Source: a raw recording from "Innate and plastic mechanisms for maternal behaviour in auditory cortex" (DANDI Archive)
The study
The authors image calcium in excitatory or inhibitory neurons of the auditory cortex of female mice while playing pure tones, recorded pup distress calls, and calls morphed to be faster or slower. They ask how much of the cortex's sensitivity to pup calls is innate, and how experience with pups and oxytocin shape it.

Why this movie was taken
It is one recording of many, made to measure how cortical neurons respond to sounds of different type and timing. Here trains of 11 kHz tones at several repetition rates were played. Sound times are not stored, so no change can be tied to a given train. The mouse is a C57BL/6 female; her experience with pups is not described. Two-photon imaging in vivo of a calcium indicator (not named) in excitatory neurons; a cell brightens as calcium rises with firing. One grey panel, scale not recorded. The clip runs 0 to 58.62 s (230 frames, about 3.9 per second), from raw frames 11-244 of 253. A 5-frame running mean (1.3 s) and slight smoothing blunt fast events; fine flickering grain is photon noise. Contrast is fixed; motion and bleaching are not corrected; the view may be rotated or mirrored. The clip was not chosen for its content and may be uneventful.

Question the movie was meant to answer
Do excitatory neurons in this field change their calcium signal while the tone trains are played, and if so which cells, when and how strongly?

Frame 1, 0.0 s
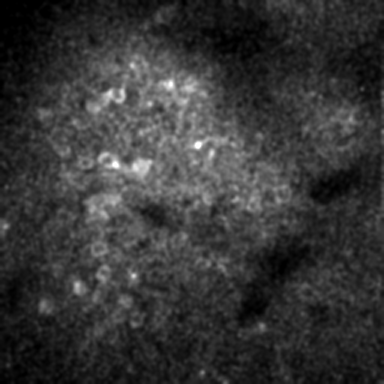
This is a living patch of auditory cortex, where excitatory neurons sit in a dense felt of dendrites and axons. Sound normally reaches such cells through the auditory thalamus and local recurrent synapses. When a neuron spikes, voltage-gated channels admit calcium, the indicator binds it and the soma brightens, then dims over roughly a second or so as calcium is pumped out. The 11 kHz trains probe whether these cells are driven by that frequency and how repetition rate matters: in other auditory cortex work, fast repetition often weakens responses through synaptic depression and inhibition, and only a sparse subset of cells responds.

At the start, many somata are dim rings, because the indicator fills the cytoplasm and is largely kept out of the nucleus. A few cells are brighter, including a ring with an intense spot on its edge and a nearby filled soma. Filled cells could be active, heavily expressing with indicator in the nucleus, or cut through the cytoplasm above or below it; one frame cannot separate these. A compact bright spot continues into a thin curved process, probably a dendrite. The diffuse glow between somata is neuropil, and the dark elongated gaps are probably blood vessels, which lack indicator and shadow tissue below. This is a baseline of brightness, not yet evidence of a sound response.

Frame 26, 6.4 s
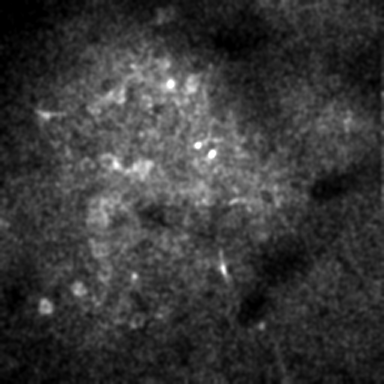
Calcium rises in a few sparse elements rather than across the population, and some of them rise together. The left-edge body with thin arms, the lowest-left soma, its smaller neighbour and the upper bright spot all fade to a low near 3.1 to 3.8 s and then recover. The left-edge body peaks near 5.4 s and the lowest-left soma near 6.1 s. They lie far apart, and the rings and vessel gaps do not blur at the low point, so a shared swing in activity fits better than tissue moving out of the plane.

A separate event starts at 5.9 s. The compact spot beside the steady one, a spindle on a thin process below, and a short curved process between them brighten within a frame or two of each other. Their size and timing suggest dendrites or axons of one neuron, or of neurons firing together, where spikes or synaptic input open calcium channels. The steady neighbour does not change. The ring with its bright edge and the filled soma also stay level, so their brightness probably reflects expression. Whether a tone train drove either event is unknown.

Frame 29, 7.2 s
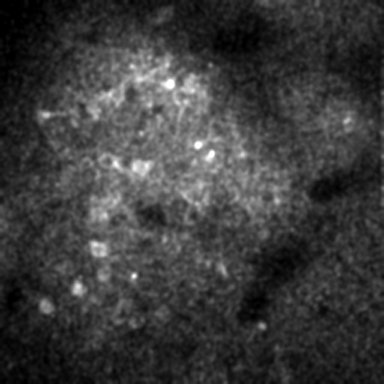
The neuropil of the whole patch begins to light up, while the earlier dendritic event ends. The felt of dendrites and axons is about 13% above its usual brightness by 7.2 s, most strongly in the upper neuropil, where fine dendrites appear. In mouse visual cortex such neuropil signals reflect the pooled activity of many axons and dendrites (PMC5519560), so this is probably a volley of input or local firing reaching much of the patch at once. Some somata join in: a lower-left soma emerges from the neuropil from 6.7 s, and the lowest-left soma's neighbour brightens. The lowest-left soma itself stays level, and the ring with the bright edge hardly changes, which argues against a general change in illumination.

The spindle and the short curved process hold until 6.9 s and drop at 7.2 s, while the compact spot fades more slowly. This fits calcium being pumped out, faster in thin processes, and the steady spot stays constant. Apparent switches between rings and discs here are no larger than the photon grain, so they do not show a change of depth.

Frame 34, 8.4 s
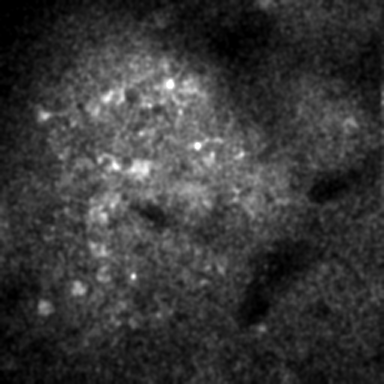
The field-wide activation peaks and decays, and this is a strong event in the neuropil. The neuropil peaks near 7.4 s at about 17% above its usual brightness, with the upper neuropil up by about 40%, and has lost more than half of the rise by 8.4 s. Allowing for the 1.3 s averaging, the underlying event probably lasted about a second. The lower-left soma peaks at 7.4 s and fades by 8.4 s, as expected after a short burst followed by calcium clearance. The neighbour of the lowest-left soma is high throughout, and a small spot to the right of the steady one and a small body between the left-edge body and the upper pair also light up.

The rings and dark vessel gaps keep their shapes within the photon grain, and the bright ring does not brighten with its surroundings, so neither tissue movement nor a flicker of the laser explains this. The compact spot fades over about a second, which fits calcium extrusion. A sound could drive such a volley, but so could spontaneous activity or an arousal-linked twitch, which modulates some auditory cortex neurons (PMC13326863).

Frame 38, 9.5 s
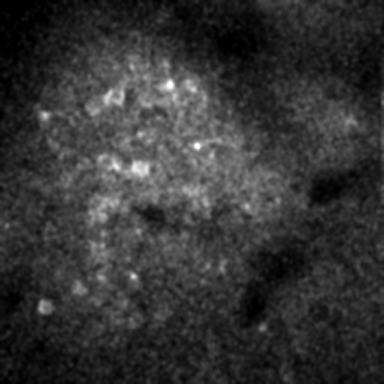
The patch returns to rest after its field-wide activation. The neuropil falls to just below its usual brightness by 9.2 s, the small spot to the right of the steady one is gone by then, and the lower-left soma has sunk back into the background. Their decline together over about a second fits calcium being pumped out after a common event. The upper pair and the ring with the bright edge stand out more clearly, as expected when the glow around them weakens; their own brightness hardly changes.

Other cells keep their own time course. The lowest-left soma brightens again to a second peak near 9.2 s while its neighbour dims, so the two are not simply sharing one input or one focus change. The left-edge body and the upper bright spot stay bright throughout, which suggests sustained or repeated calcium entry there. The filled soma and steady spot do not change, still favouring strong expression over firing.

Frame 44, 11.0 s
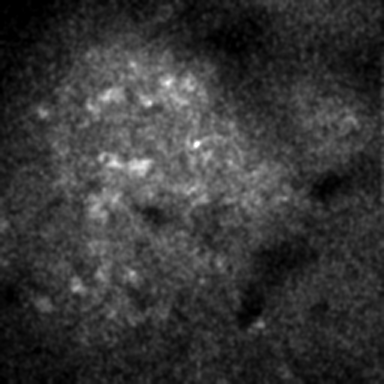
The tissue shifts sideways here, so brightness changes in this interval are hard to read as firing. From about 10.2 s the upper pair, the ring with the bright edge and other fixed outlines blur together, worst near 10.5 s, and the field begins to slide by roughly an eighth of a soma's width. This affects several cells at once, which calcium in individual neurons would not do. A small movement in depth may accompany it, but one plane cannot show that.

The left-edge body, the upper bright spot and the lowest-left soma also fade over this second. They faded together near 3.1 s without any blurring, and the steady spot keeps its brightness through the shift, so part of this decline is probably a shared fall in calcium. The neighbour of the lowest-left soma wavers without a clear trend. A compact spot below and left of the upper bright spot seems to emerge by 10.8 s, but it is weak and appears during the blur, so it is not good evidence of calcium entry.

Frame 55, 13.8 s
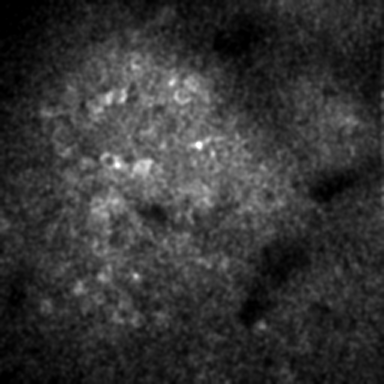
The tissue settles after its sideways shift, and several neurons become easier to see without any rise in calcium. Outlines of the ring with the bright edge, the upper pair and the vessel gaps are still softened at 12.3 s and are back to their usual clarity by about 12.8 s. Recovery across separate structures points to the end of a movement, since firing would brighten the cytoplasm of individual cells. The bright point among the lower somata sharpens again for the same reason and is probably a fixed neurite.

Meanwhile the group that rose together earlier stays quiet. The lowest-left soma is nearly lost at 12.3 s and only a faint outline at 13.8 s, and the left-edge body and upper bright spot are also low. The steady spot and the filled soma hold their brightness, so these cells are probably at low calcium, not hidden by a general loss of signal. The neuropil also stays level at its resting brightness. The patch therefore shows a quiet spell lasting about two seconds.

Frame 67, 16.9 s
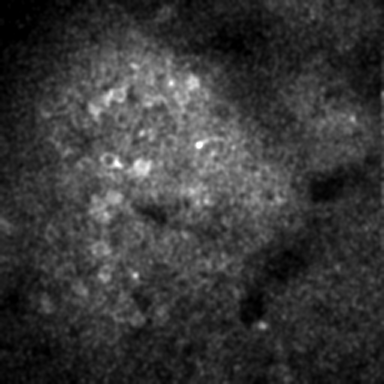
Two separated cells show calcium transients that peak together. The lowest-left soma brightens by 14.8 s, peaks near 15.4 s and is faint again by 16.9 s. A cell-body-sized patch below the steady spot, beside the vessel gap, also brightens from about 14.6 s, peaks near 15.4 s and weakens by 16.9 s. A short burst of spikes followed by calcium clearance would fit both. The rings and vessel gaps keep their usual shapes, and the neuropil stays at its resting level, so neither movement nor a field-wide volley explains them. Two cells could share an input, or the match could be chance.

The left-edge body rises slightly at the same time as the lowest-left soma and falls with it. The soma beside the upper bright spot brightens from about 15.4 s and remains bright at 16.9 s, a modest change that suggests longer-lasting calcium entry. The apparent break-up of rings and the dark gaps among the lowest somata are no larger than the photon grain and carry no reading of depth.

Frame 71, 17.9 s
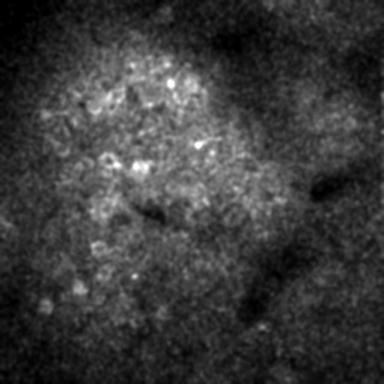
A second field-wide activation sweeps through the patch. The neuropil begins to brighten near 16.9 s and peaks at 17.7 s, about 14% above its usual level, some 10.3 s after the earlier peak at 7.4 s. It is strongest in the upper and upper-left neuropil, where the rise reaches about 30%, so dendrites and axons there are probably receiving or carrying a volley of spikes. The lowest-left soma and its upper-right neighbour brighten with it, as does the small body between the left-edge body and the upper pair, which also took part in the first event. The upper bright spot rises steadily too.

The rings stay crisp and the vessel gaps neither brighten nor change shape beyond the photon grain, which argues against movement and against a change in illumination. A regular stimulus could recur at such an interval, but two events do not make a rhythm and the sound times are missing. A spontaneous shift in cortical state is an equal alternative.

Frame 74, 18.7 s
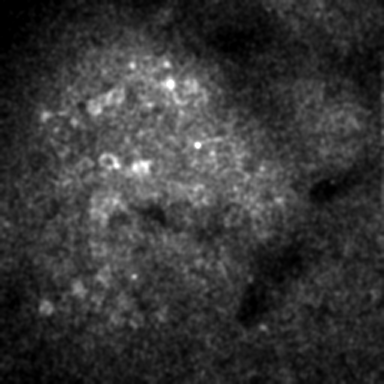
The second field-wide activation decays. The neuropil falls from its peak to about 5% above rest by 18.4 s and lower still by 18.7 s, about as fast as after the first event, which fits calcium extrusion after a brief common drive. The upper-right neighbour of the lowest-left soma peaks near 18.2 s and dims by 18.7 s, so its transient follows the neuropil closely.

Other elements outlast it. The lowest-left soma stays bright, the small body between the left-edge body and the upper pair is still high, and the upper bright spot remains intense. Continued spiking, or a slower fall of calcium in those structures, could explain the difference. One neuron of the upper pair, the one farther from the upper bright spot, is slightly brighter than before by 18.7 s, but the step is small. The ring with the bright edge and the filled soma hold their outlines within the photon grain, and the vessel gap below them does not change lastingly, so there is no secure sign of a depth shift.

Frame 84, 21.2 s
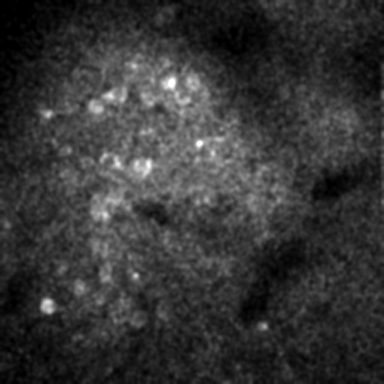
One neuron of the upper pair, the one farther from the upper bright spot, gives the clearest calcium transient so far, probably from a burst of spikes. It brightens slightly by 18.9 to 19.2 s, flares at 19.5 s, stays at the display's ceiling through 20.5 s, then falls to near its starting brightness by 21.2 s. Its brightness more than doubles, and the true peak is higher because it is clipped. Its adjoining partner and the ring with the bright edge do not flare with it, and fixed outlines stay sharp, so movement does not explain it. The plateau is as long as the averaging window, so the main burst may have lasted only a fraction of a second. Short processes beside the cell also appear, consistent with calcium entering its proximal dendrites.

The lowest-left soma climbs as well, more slowly, from about 18.9 s to a maximum near 20.5 s, and it is still a bright disc at 21.2 s. This looks like sustained firing over a second or more. Its neighbour rises briefly near 20.5 s, and the left-edge body is also high. Any link to a tone remains unknown.

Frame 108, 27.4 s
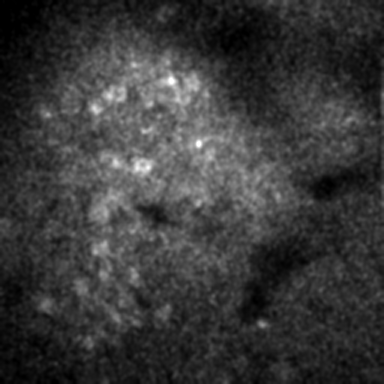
The lowest-left soma ends a long calcium transient, pumping calcium out after firing. It stays near its peak until 22.0 s, drops sharply by 23.3 s and is a faint outline at 24.3 s, while the ring with the bright edge stays crisp. The left-edge body and the upper bright spot decline over the same two seconds, so their activity again swings with this cell's.

A second neuron group is active lower down. An intense point at the edge of the lower-left soma, below the patch beside the vessel gap, lights up from 21.8 to 23.6 s, peaking near 22.8 s, while the soma itself stays dim. At the same time a short process among the lowest somata brightens. Both go dark, then both return near 26.4 s, this time with much of the lower-left soma, and fade by 27.4 s. That soma also brightened at 7.4 s. The pairing of point and distant process suggests neurites driven together, perhaps parts of one axon or dendrite, and the soma joining only once suggests it is a separate cell or needs stronger drive. None of this can be tied to a tone.

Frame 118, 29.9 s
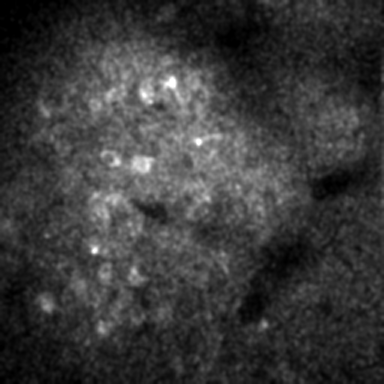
A third, weaker field-wide activation passes through the patch, and then the tissue shifts. The neuropil peaks at 27.9 s, about 11% above its usual brightness and 10.2 s after the second event, so volleys of this kind are arriving at nearly equal intervals. It dips by 28.7 s and rises again toward 29.9 s. Between about 28.7 and 29.7 s the rings and vessel gaps blur together and the field slides by roughly an eighth of a soma's width, so brightness changes in that second are less secure.

Several small sites nevertheless brighten sharply. The neuron below and left of the upper bright spot shows a rounded body at 29.4 s that is strongest at 29.9 s. The intense point at the edge of the lower-left soma returns from 29.2 s and is bright at 29.9 s, and a soma at the bottom of the lowest group roughly doubles in brightness. The point has flashed in this place before without any blurring, at 22.8 and 26.4 s, so renewed calcium entry is likelier there. For the two somata, movement into the plane remains possible.

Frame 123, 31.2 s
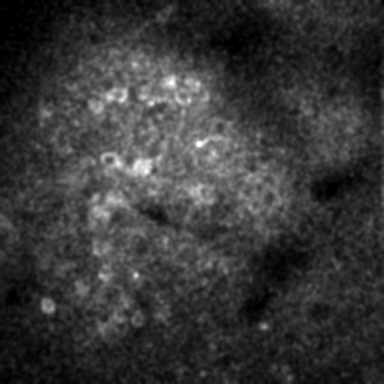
The cells that had just lit up fall back, and the tissue settles after its shift. The soma at the bottom of the lowest group and the intense point beside the lower-left soma both peak near 30.2 s, and both have mostly faded by 31.2 s. The short process among the lowest somata brightens with the point, as it did at 22.8 and 26.4 s. This third joint appearance, about 3.8 s after the last, strengthens the view that the two are neurites driven together. The neuron below and left of the upper bright spot dims from 30.2 s to a weak outline, as calcium clearance would produce.

The lowest-left soma brightens to a peak near 30.7 s and then starts to fall, a probable short burst. The neuropil is still about 5% above rest, so some shared drive may remain. Rings sharpen in step by 30.7 s, including one of the upper pair and a neuron below and right of the upper bright spot. That marks the end of the shift, since firing would not redraw several cells' outlines at once.

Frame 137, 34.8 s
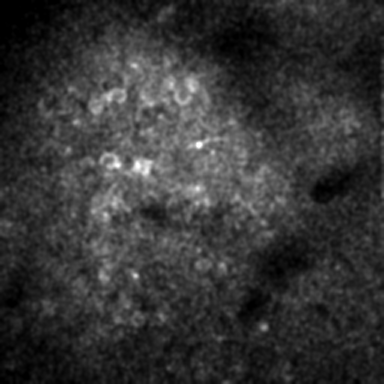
A cell-body-sized patch below the steady spot, beside the vessel gap, gives this interval's clearest calcium transient. It brightens from about 31.5 s, is strongest from 32.3 to 33.3 s and weakens by 34.6 s. A rise lasting more than a second is longer than one brief burst would give after averaging, so spiking probably continued, and pumps then cleared the calcium. The ring with the bright edge and the filled soma do not brighten with it, and the rings and vessel gaps keep their usual clarity, so movement is unlikely. The same patch rose near 15.4 s.

The small body between the left-edge body and the upper pair is also brighter from about 32.3 s. The other group goes quiet: the lowest-left soma fades steadily from 31.5 s to near its floor by 34.8 s, and the upper bright spot dims late and quickly. A shared fall in calcium fits these widely separated elements better than a change of plane, since the fixed outlines between them do not change. The neuropil is at rest, with no field-wide event here.

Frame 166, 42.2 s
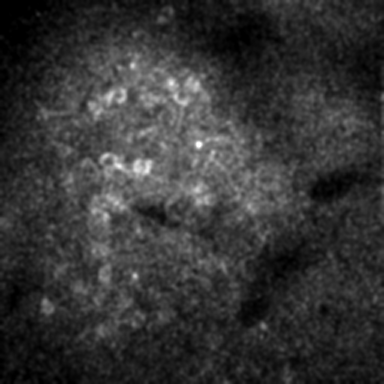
The slowly varying group falls to its lowest activity and recovers, while a few other cells show transients. The lowest-left soma is nearly absent and the upper bright spot and left-edge body are at a low near 36 to 37 s. The upper spot is bright again by 39.9 s, the other two are higher by 40.7 s, and all three lie far apart. Rings and vessel gaps keep their shapes within the photon grain, so a shared change in calcium fits better than tissue moving in depth. The neuropil rises only about 4% near 38.4 s, a faint event at about the spacing of the earlier field-wide ones.

The patch below the steady spot brightens twice, near 39.9 and 41.5 s, which supports repeated firing. The soma at the bottom of the lowest group flashes from 39.2 to 40.2 s. The neuron of the upper pair that flared at 19.5 s is a slightly brighter ring at 41.0 s, while its partner does not change; a small calcium rise is possible, but it is close to the noise.

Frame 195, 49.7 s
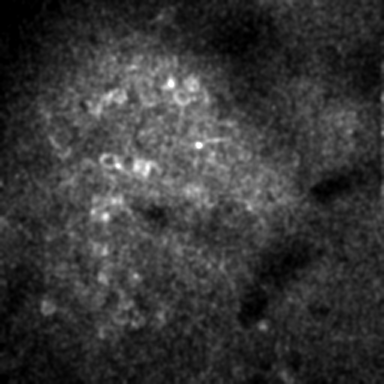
One neuron fires repeatedly while the rest of the patch is quiet. The soma at the bottom of the lowest group brightens near 42.7 s, again weakly near 46.8 s, and from 47.9 to 49.1 s with a peak at 48.6 s, falling back between. Each rise lasts about a second and recurs in one place, as expected of separate short bursts. The rings and vessel gaps keep their usual clarity, so movement does not explain it.

The upper bright spot sinks to a low near 44.5 s, with the left-edge body low until about 47 s. Both recover toward 49.7 s, a slow shared swing like those before. The lowest-left soma wavers with small rises near 46 and 49 s. The neuropil stays near rest, with no clear field-wide event even near 48 to 49 s, where the earlier spacing of about 10 s would have put one. A bright point inside the patch beside the vessel gap at 49.7 s is not the point that flashed earlier, which stays dark. The dark round profile between the ring with the bright edge and the filled soma is a fixed feature, seen throughout.

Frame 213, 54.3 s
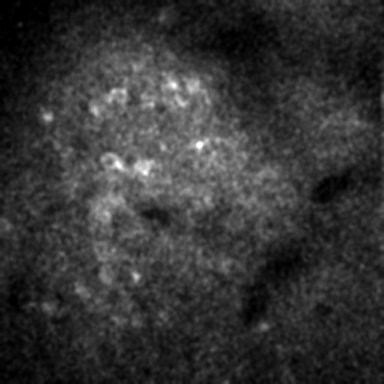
The lowest-left soma and the patch below the steady spot fire again, and their peaks are close together. The lowest-left soma starts from a low at 49.9 s, peaks near 52.2 s and is faint by 54.3 s. The patch brightens from about 50.2 s, is strongest near 51.2 s and is gone by 53.5 s. Bursts of spikes followed by calcium clearance fit both. Through the rise and the peaks the rings and vessel gaps keep their usual clarity, and the ring with the bright edge and the filled soma do not rise, so movement is an unlikely cause. The outlines soften a little only at 53.8 to 54.3 s, after both had mostly declined.

The upper bright spot is at its highest near 52 s and weakens by 54.3 s, in step with the lowest-left soma. The left-edge body rises with them, then makes its own peak at 53.8 s as a compact spot, probably local calcium entry, although the slight softening then makes its shape less certain. The neuropil is within about 2% of rest, so this is activity in a few cells and not a field-wide volley.

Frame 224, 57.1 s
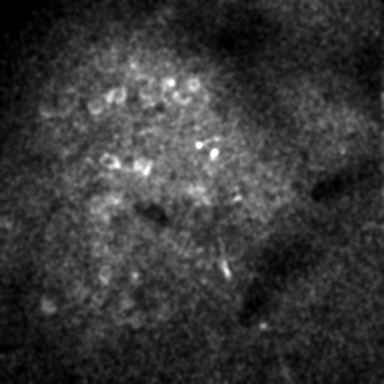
Three thin structures, probably neurites of one neuron or of neurons firing together, light up in unison twice. The compact spot beside the steady one, the spindle below it and the short process between them are faint at 54.8 s, bright from 55.0 to 56.1 s, nearly gone by 56.6 s and bright again at 57.1 s, more strongly than before. The steady spot, the ring with the bright edge and the filled soma do not flash with them, and fixed outlines stay as clear as usual through both episodes. The same three brightened together near 6 s.

Joint calcium entry, for example from spikes spreading through the processes, therefore fits better than a jump in depth, which should also change the neighbours. The first episode lasts about as long as the 1.3 s averaging window, so the event itself was probably only a fraction of a second, and a fast fall is plausible in thin processes. The lowest-left soma recovers gradually from 54.5 s, a slower rise than a single burst. The neuropil is just starting to brighten at 57.1 s.

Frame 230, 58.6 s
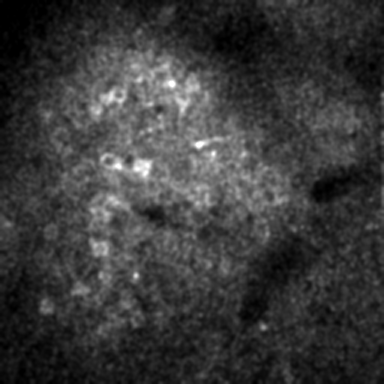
The patch enters another field-wide activation as the movie ends. The neuropil is about 7% above rest at 57.9 s and about 10% at 58.6 s, still climbing, so its peak and decay are not seen. Several elements that joined the first such event rise with it: the lower-left soma becomes a small outlined body from 58.1 s, the neighbour of the lowest-left soma brightens, and the small spot to the right of the steady one and the processes of the upper neuropil reappear. The repeat of these participants suggests that a partly fixed set of neurons is recruited.

The compact spot, the spindle and the short process hold until 57.9 s and then dim, leaving a fainter remnant at 58.6 s that has not reached their resting level in the spot. A decline with a tail over about half a second is what calcium clearance would give, and fixed outlines remain clear, so they need not have left the plane. The flare near 19.5 s is still the brightest single-cell event, and no response can be assigned to a tone train.

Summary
Excitatory neurons in this patch of auditory cortex receive sound-driven input through thalamic and local synapses. When they spike, calcium enters, the indicator brightens, and pumps then clear the calcium. The movie shows three kinds of activity. First, the whole neuropil, the felt of dendrites and axons, brightens for about one to two seconds at 7.4, 17.7 and 27.9 s, by about 17, 14 and 11%. A faint rise follows at 38.4 s, and another is under way when the clip ends. Second, single cells give transients: one neuron of the upper pair flares at 19.5 to 20.5 s, and the lowest-left soma is high from 20.0 to 22.3 s. Third, the lowest-left soma, the left-edge body and the upper bright spot rise and fall together over several seconds.

The rings, the dark round profile and the vessel gaps change little beyond photon grain. Clear movement of the tissue, mostly sideways as far as one plane can show, blurs them only near 10 to 12 s and 29 to 30 s. Most of the turnover in the other cells is therefore probably calcium, although a small depth component cannot be excluded without a second label.

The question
The movie answers yes for calcium changes and cannot answer for responses to tones. The upper-pair neuron more than doubled in brightness near 20 s, a lower bound because it is clipped. The lowest-left soma roughly doubled at 20 to 22 s, with smaller peaks near 6, 9, 15.4, 30.7 and 52.2 s. The lower-left soma fired near 7.4 and 26.4 s, the patch below the steady spot near 15.4, 33, 40 to 41.5 and 51.2 s, and a soma at the bottom of the lowest group near 30, 40, 43 and 48.6 s; its rises at 29 to 30 s overlap movement. The ring with the bright edge and the filled soma changed little. Strength is approximate, since contrast is fixed and peaks are averaged. Without sound times no event can be called evoked, and silence in other cells cannot be established.

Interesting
First, the neuropil rises are spaced about 10.3 s apart, though none is clear near 48 s. This could be a response to regularly repeated trains, with strength varying by repetition rate or adaptation, or a slow spontaneous rhythm or arousal-linked twitches, which pure tones can also trigger in mice (PMC13326863). I am confident that the rises are real and not that they are evoked. Sound times and a video of the face would decide.

Second, widely separated structures shared slow swings in brightness. The same ones rose and fell together in two other recordings of this field made with other tones, so the coupling probably belongs to the circuit or the animal's state and not to one stimulus. A shared depth drift is the rival explanation; a calcium-insensitive label would test it. I favour activity, with moderate confidence.

Third, the compact spot, the spindle and the short process between them flashed together near 6 s and at 55 to 58 s, and the spot and spindle did so once in the pure-tone recording. They could be neurites of one neuron or of co-active neurons. I favour shared calcium entry, with moderate confidence. A depth stack would show whether they connect. A point beside the lower-left soma and a short process nearby paired in the same way at 22.8, 26.4 and 30.2 s.

